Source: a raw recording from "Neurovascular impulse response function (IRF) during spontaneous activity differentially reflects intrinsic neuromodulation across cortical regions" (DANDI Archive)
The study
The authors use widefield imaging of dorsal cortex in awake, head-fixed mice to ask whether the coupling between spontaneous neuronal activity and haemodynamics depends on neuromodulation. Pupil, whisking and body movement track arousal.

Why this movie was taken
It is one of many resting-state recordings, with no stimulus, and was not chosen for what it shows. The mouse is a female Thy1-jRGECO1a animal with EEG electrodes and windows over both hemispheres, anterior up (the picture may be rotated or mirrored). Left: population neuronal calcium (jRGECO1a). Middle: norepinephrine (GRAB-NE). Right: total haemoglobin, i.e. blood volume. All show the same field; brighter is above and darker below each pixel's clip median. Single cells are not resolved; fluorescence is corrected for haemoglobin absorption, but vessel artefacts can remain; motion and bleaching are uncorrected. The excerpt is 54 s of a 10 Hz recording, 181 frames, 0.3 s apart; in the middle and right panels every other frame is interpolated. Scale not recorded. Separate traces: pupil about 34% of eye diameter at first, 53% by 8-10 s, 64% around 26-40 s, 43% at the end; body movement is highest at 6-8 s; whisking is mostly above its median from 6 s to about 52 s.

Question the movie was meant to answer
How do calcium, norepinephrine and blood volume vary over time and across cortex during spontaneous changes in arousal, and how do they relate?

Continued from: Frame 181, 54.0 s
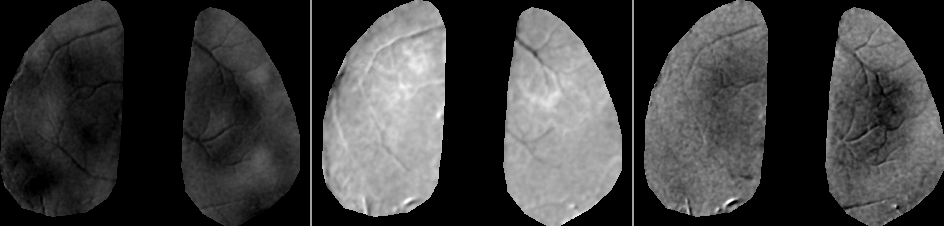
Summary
Cortical excitatory neurons raise local demand, arterioles answer with delayed dilation, and norepinephrine can alter both. At 0 s the quiet cortex showed patchy calcium and a blood-depleted centre in the second hemisphere. As movement, whisking and pupil size increased, medial neurons in both hemispheres activated (6.0-6.6 s), with near-global activation at 7.5 s. Arterioles filled about a second after the medial onset; blood volume peaked near 9.6 s, then drained. Calcium narrowed to anterolateral areas, probably whisker-related, with lateral bursts at 17.4 s, when whisking was strongest, and 19.5 s; blood volume rose after each. While the pupil was wide, shared medial activation recurred from 24.6 to about 42 s, interrupted by brief silences, including a paired one at 34.8 s. Medial supply stayed raised through some silences but fell with others. From 42.6 s, as movement dropped, medial neurons quietened and lateral activity alternated. By 54.0 s calcium was low almost everywhere and the central depletion had returned. GRAB-NE was high at both ends and often low between.

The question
Partly. Greater arousal accompanied broader, shared calcium activity, and blood volume followed calcium, with similar correlation at lags of about 0.6 to 1.8 s (7.5, 18.3, 20.4-21.0, 37.2 s). Blood volume also rose and fell with the pupil, as a global haemodynamic component does in other mice (PMC4922613). Coupling varied: supply fell at once with calcium at 33.6 s, and the second hemisphere's anterolateral supply was high at 25.2 s while much nearby calcium was low. GRAB-NE opposed blood volume strongly, without measurable delay (correlation about -0.8), and was high when the pupil was small, contrary to a simple arousal relation. Immediate mirroring favours an optical effect over slower constriction, and uncorrected widefield GRAB-NE responses resembled those of inert GFP elsewhere (PMC12119086). Against this, a mutant-sensor control mouse shows only a weak inverse relation (about -0.2), and its filling arterioles do not darken. Norepinephrine's contribution is therefore unresolved. Brain motion sharpens vessel edges but does not track the whole-field swings. Sampling of GRAB-NE and haemoglobin every 0.6 s, and a single arousal episode, prevent a test of whether neuromodulation changes coupling.

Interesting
1. Blood volume varies more in the second hemisphere (standard deviation about 0.9 against 0.5 µM), although calcium varies at least as much in the first. The same side also varies more in two other recordings of this mouse, but the mutant-sensor mouse is nearly symmetrical. Arteriolar reactivity could differ, but so could window quality. The difference is clear, its cause unknown. Test: compare sides across mice, with matched sensory stimulation and a carbon dioxide challenge.

2. Paired medial silence occurs at 34.8 s with the pupil still wide, but as movement and whisking briefly ease. Movement-related drive may have paused, or synchronised silent phases may persist during arousal. I am confident of the silence, not its mechanism. Test: align calcium with EEG and movement, and record unit activity and thalamic input.

3. Anterior cortex dominates GRAB-NE swings, especially in the first hemisphere: dark at 18.6 s, bright at 40.8 and 52.8 s. Haemoglobin varies most elsewhere, in the second hemisphere's centre and lateral cortex, so absorption alone should not give this map. Regional release or uneven sensor expression could; confidence in release is low. Test: map expression, use the norepinephrine-insensitive sensor in matched mice, and silence locus coeruleus axons.

